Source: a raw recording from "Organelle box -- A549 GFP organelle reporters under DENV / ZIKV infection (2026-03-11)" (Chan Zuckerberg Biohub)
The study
Live A549 human lung adenocarcinoma cells, each well carrying one of six GFP-tagged organelle markers, were imaged in 3D every 6 h on a spinning-disk confocal, in two uninfected replicate wells, a Dengue-virus well and a Zika-virus well. The collection allows organelle markers to be compared with and without infection.

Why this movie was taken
It is one of 17 uninfected control fields for this marker (this one in well B5), not chosen for what it shows. Left: GFP-tagged EDC4, a marker for P-bodies, as a maximum projection that may not span the whole cell depth, at gamma 0.7; the brightest parts can saturate. Right: label-free phase, one plane, reconstructed from brightfield. Scale 0.353 µm per pixel. There are only 4 frames, at 0, 6, 12 and 18 h after the first; no virus was added to this well. Cells can move, divide or detach unseen between frames. Bleaching, drift and focus are uncorrected; contrast is fixed across this marker's movies. Fields of one well may overlap. Machine-predicted nucleus and membrane channels are not shown.

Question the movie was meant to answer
In uninfected cells, how are the EDC4 signal and the cells' shape, number and arrangement at each time point, and does anything change over 18 h?

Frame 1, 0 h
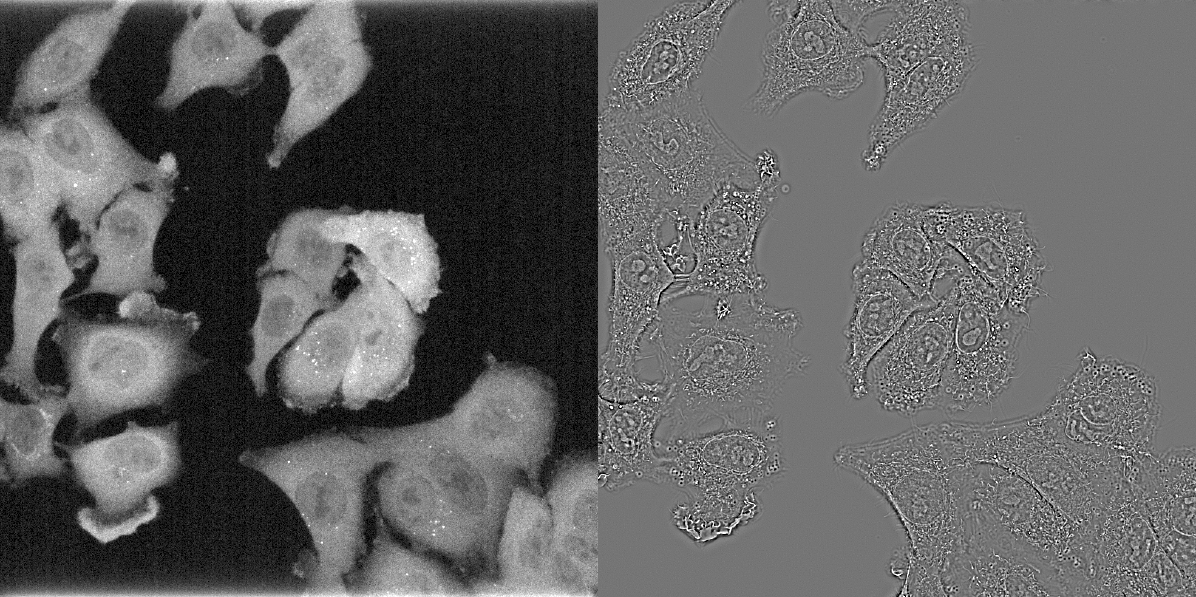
EDC4 is a scaffold of the mRNA decapping machinery. It joins DCP1 to the decapping enzyme DCP2 and gathers with untranslated mRNA and repressors such as DDX6 in P-bodies, membraneless cytoplasmic condensates, many of whose proteins exchange with a soluble pool. In other work, P-bodies shrink when free mRNA is scarce, disperse in mitosis, and can be reduced by flaviviruses. This uninfected well therefore shows how much EDC4 and the cells vary without virus.

At the start, most of the EDC4 signal is diffuse in the cytoplasm and weaker in the nuclei, with only a few small puncta in most cells, probably P-bodies. The diffuse part probably reports soluble EDC4, perhaps with some autofluorescence. Cells differ widely: in the five-cell central island, three carry roughly ten distinct puncta each, most obvious in one where they cluster beside the nucleus, while the other two show almost none. Two of the punctate cells are also the brightest in diffuse signal; they may express more EDC4 or simply be thicker. P-body number also rises through S phase in other cells (PMC3534667), so cell-cycle stage could add to the spread.

The A549 cells are subconfluent, spread in epithelial patches with open substrate between them. Phase shows intact nuclei with nucleoli and granular cytoplasm, and no rounded mitotic cell is evident. Ruffled edges and tapered tails suggest that some cells are migrating; their bright EDC4 rims probably reflect thick, folded cytoplasm rather than P-bodies.

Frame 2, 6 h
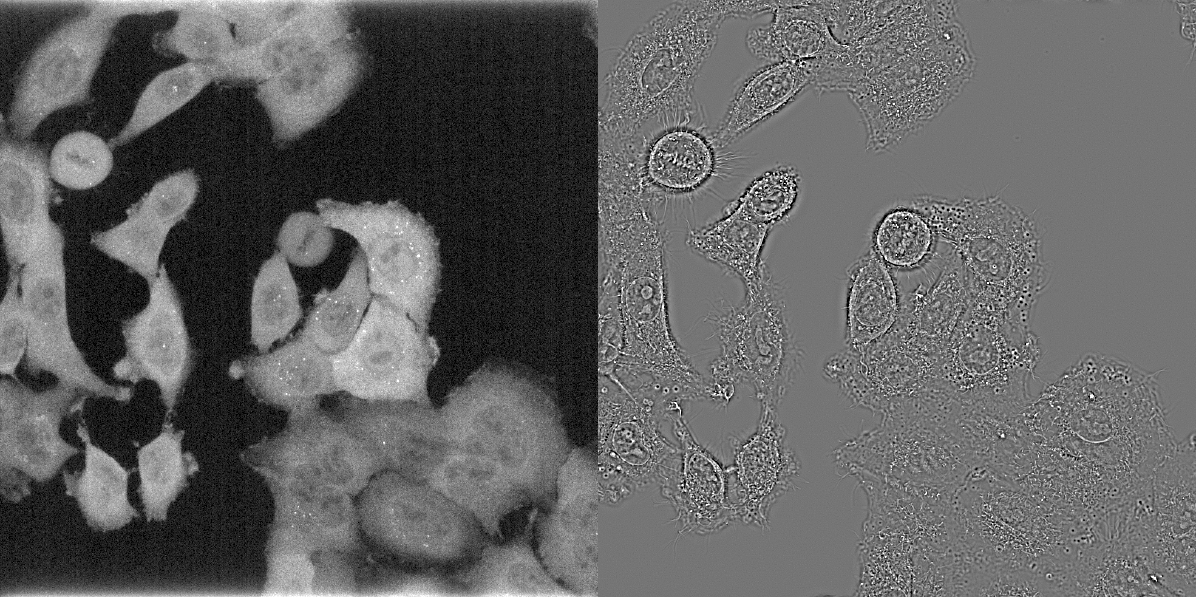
Two cells have entered mitosis, showing that this uninfected population is cycling. One lies by the left-hand patch and the other at the edge of the central island. Both have rounded up, and retraction fibres still anchor the first to the substrate. In each, EDC4 fills the cell except for a dark central bar, probably chromosomes aligned at metaphase: nuclear envelope breakdown lets the protein mix throughout the cell, but condensed chromatin excludes it. Each keeps only one or two puncta, fitting the P-body disassembly seen by live imaging in other cells (PMC3534667), though the earlier count of the left-hand cell is unknown and the island cell probably came from a puncta-poor one.

Two small, similar cells now sit near where the bright ruffled cell was, probably its daughters. The island has gone from five cells to six, and two adjacent, dimmer cells with several puncta each now lie where one punctate cell was; division could explain both, but was not seen. Puncta are not confined to this pair: the two bright island cells still carry about ten each, and the spindle-shaped cell now shows a few.

The lower patch has spread to meet the island, and its dimmer EDC4 probably reflects thinner cells. Several left-hand cells have meanwhile drawn in to spindle shapes with wider gaps between them, so the covered area barely changes, at about 45% of the field. Most interphase cells outside the island still have few puncta, with no clear population-wide shift.

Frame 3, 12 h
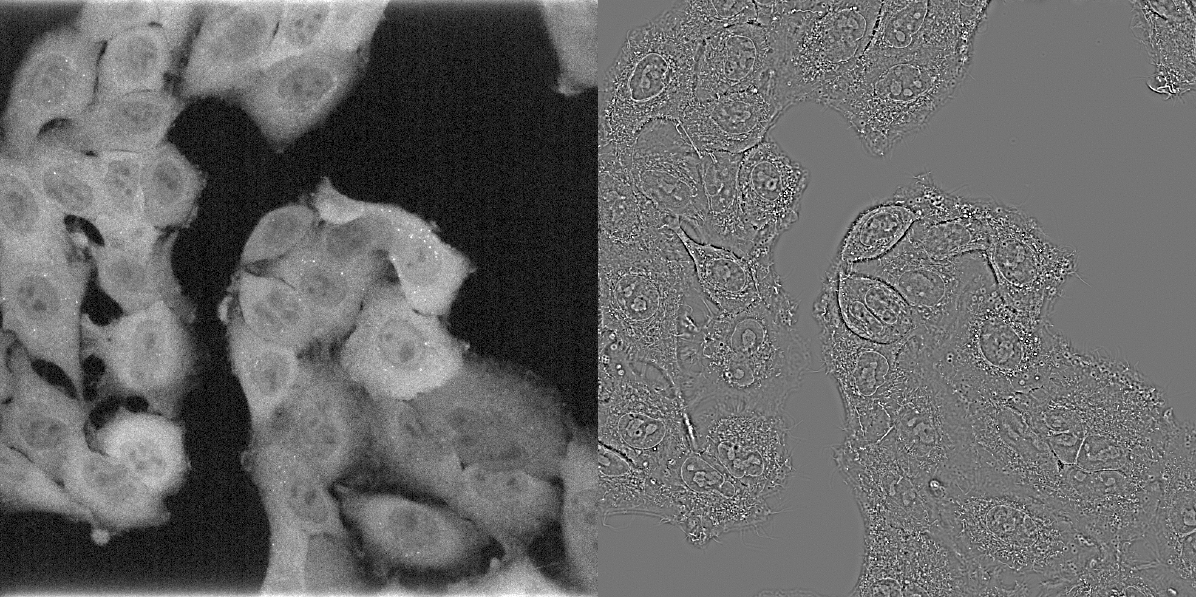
The A549 cells have finished the divisions seen at 6 h and are closing up into epithelial sheets. Neither rounded cell remains, and flat interphase cells occupy both sites, each with a nucleus that again holds less EDC4 than the cytoplasm, as expected once envelopes re-form. The darker spots inside are nucleoli, which exclude the protein. The island has gained about one cell, fitting division there, though the daughters cannot be traced with certainty. One compact island cell, near where the spindle-shaped cell and the metaphase cell lay, now holds two closely apposed nuclei; incomplete cytokinesis could explain this, but no step of it was caught.

On the left, separate spindly cells have spread and joined, leaving only small holes, while the island has merged broadly with the lower patch. Cells now cover about 58% of the field, up from 45%. Spreading, migration, division and cells entering the field probably all contribute; a gap of roughly 10 to 25 µm still separates the two sheets.

Distinct EDC4 puncta have become sparser, from about 3.3 to 1.4 per 1,000 µm² of cell area, while the diffuse signal persists. The fall is uneven: two island cells where the dimmer punctate pair lay now show only about two to five each, whereas the broad cell on the island's outer edge keeps a dozen or more. P-bodies may have dissolved, fused or left the projected depth, and newly divided cells start with fewer in other work (PMC3534667). General dimming is slight and would not by itself hide bright puncta. A fall of this kind can therefore occur without virus.

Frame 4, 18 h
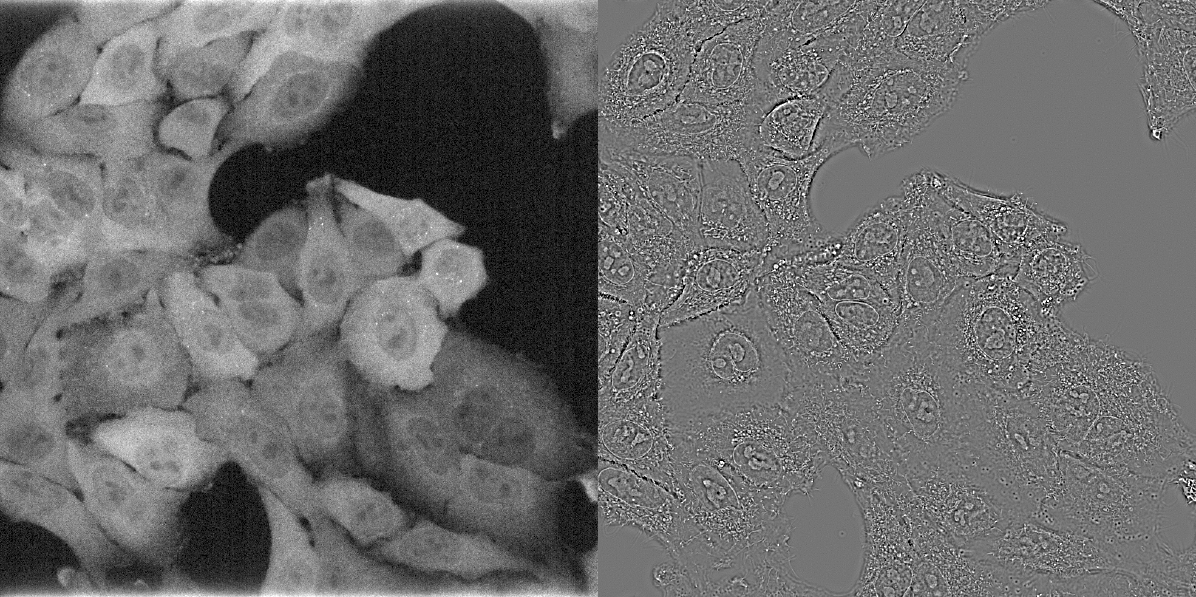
The A549 sheets on either side of the central gap have now met, turning the free edges that faced each other into cell-cell contacts; cells cover about 68% of the field, up from 58%. Left-hand cells have spread against the island, with beaded, probably overlapping or ruffled edges at one contact. Within the former gap, open substrate remains only above and below the bridge, while the island's outer flank is still a free edge. The smooth, concave margin of the upper space probably reflects tension between anchored cells.

At the island's outer edge, two compact cells with several puncta each now sit where one broad punctate cell lay. Division could explain this, but no mitosis was caught and rearrangement remains possible. The compact island cell with two nuclei still has both inside one outline, so a failed or much delayed cytokinesis is more likely than a division just finishing.

Intact nuclei still hold less EDC4 than cytoplasm, and the brighter, compact cells are probably thicker. Distinct puncta are now few and patchy, about 1.0 per 1,000 µm² against 1.4 at 12 h and about 3.5 at the start. Over 18 h this control therefore changes through growth and packing, and also through a loss of detectable EDC4 puncta, while the diffuse pattern stays the same. True P-body loss, a shift in the depth captured, or a younger mix of cell-cycle stages after division could each contribute; this movie cannot separate them.

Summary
EDC4 scaffolds the decapping complex and partitions between a soluble cytoplasmic pool and P-bodies. In these uninfected A549 cells the soluble-type signal dominates throughout: diffuse in the cytoplasm, lower in nuclei, with few puncta in most cells.

At 0 h the cells form separate patches with open substrate between them, covering about 44% of the field. By 6 h, two rounded cells, apparently at metaphase, show that the population is cycling; EDC4 fills each except for a central bar, probably the aligned chromosomes. The central island has merged with the lower patch, but left-hand cells have drawn in, so coverage is unchanged. By 12 h both mitotic sites hold flat interphase cells with nuclei, left-hand gaps have shrunk, and coverage is about 58%. By 18 h the left and central sheets have met and coverage is about 68%. Division, spreading and migration probably all fill the space, although the 6 h gaps hide most individual events.

Puncta stay patchy, concentrated in a few island cells, and become sparser: about 3.5 per 1,000 µm² of cell at 0 h, 3.3 at 6 h, 1.4 at 12 h and 1.0 at 18 h. Visible change is therefore in population growth and packing and in detectable puncta, while the diffuse EDC4 pattern is steady.

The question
The movie answers partly. All four frames show mostly diffuse EDC4, weaker in nuclei, with sparse puncta and strong cell-to-cell variation. Cells are spread and partly isolated at 0 h; two are mitotic at 6 h; sheets expand at 12 h and join at 18 h. Visible cells rise from roughly two dozen to about forty, by a rough count that includes cells entering the field.

Distinct puncta roughly halve in number while cell area rises by about 70%. The diffuse signal dims only slightly, by roughly 15%, too little to hide bright puncta, but the projection may omit depth and faint puncta are missed in every frame. Two other uninfected fields also lost puncta over the first 12 h; one kept falling and one partly recovered by 18 h, so the decline is not peculiar to this field but its course varies. One field cannot represent the well or show infection effects; infected wells would need to be compared with controls at the same time point.

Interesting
1. Puncta-rich cells recur in the central island at every time point, while most other cells have few. Higher EDC4 expression, a P-body-favouring state, cell-cycle stage, local stress or thickness could explain it. Inheritance of number is less likely, since P-body counts did not correlate between mother and daughter cells and rose through S phase in other work (PMC3534667). Confidence is moderate for the pattern, low for any cause. Test: track every 10 min with a cell-cycle reporter, count puncta in full 3D, and co-stain DDX6 and DCP1A.

2. Both metaphase-like cells retain one or two puncta at 6 h. Some P-bodies may survive mitosis, or these may be other aggregates. Confidence is low: two cells, neither traced with certainty. Test: image through division with a DNA dye and a second P-body marker.

3. Some cells hold two apposed nuclei, clearly outlined in phase: one compact island cell at 12 and 18 h, and a large dim cell in the lower patch at 18 h. Failed cytokinesis is a likely origin, but cell fusion, overlap or a deeply lobed nucleus remain possible. Confidence is moderate to high for two nuclei in the island cell, low for the cause. Test: membrane and DNA staining in 3D, then compare puncta per cell volume.

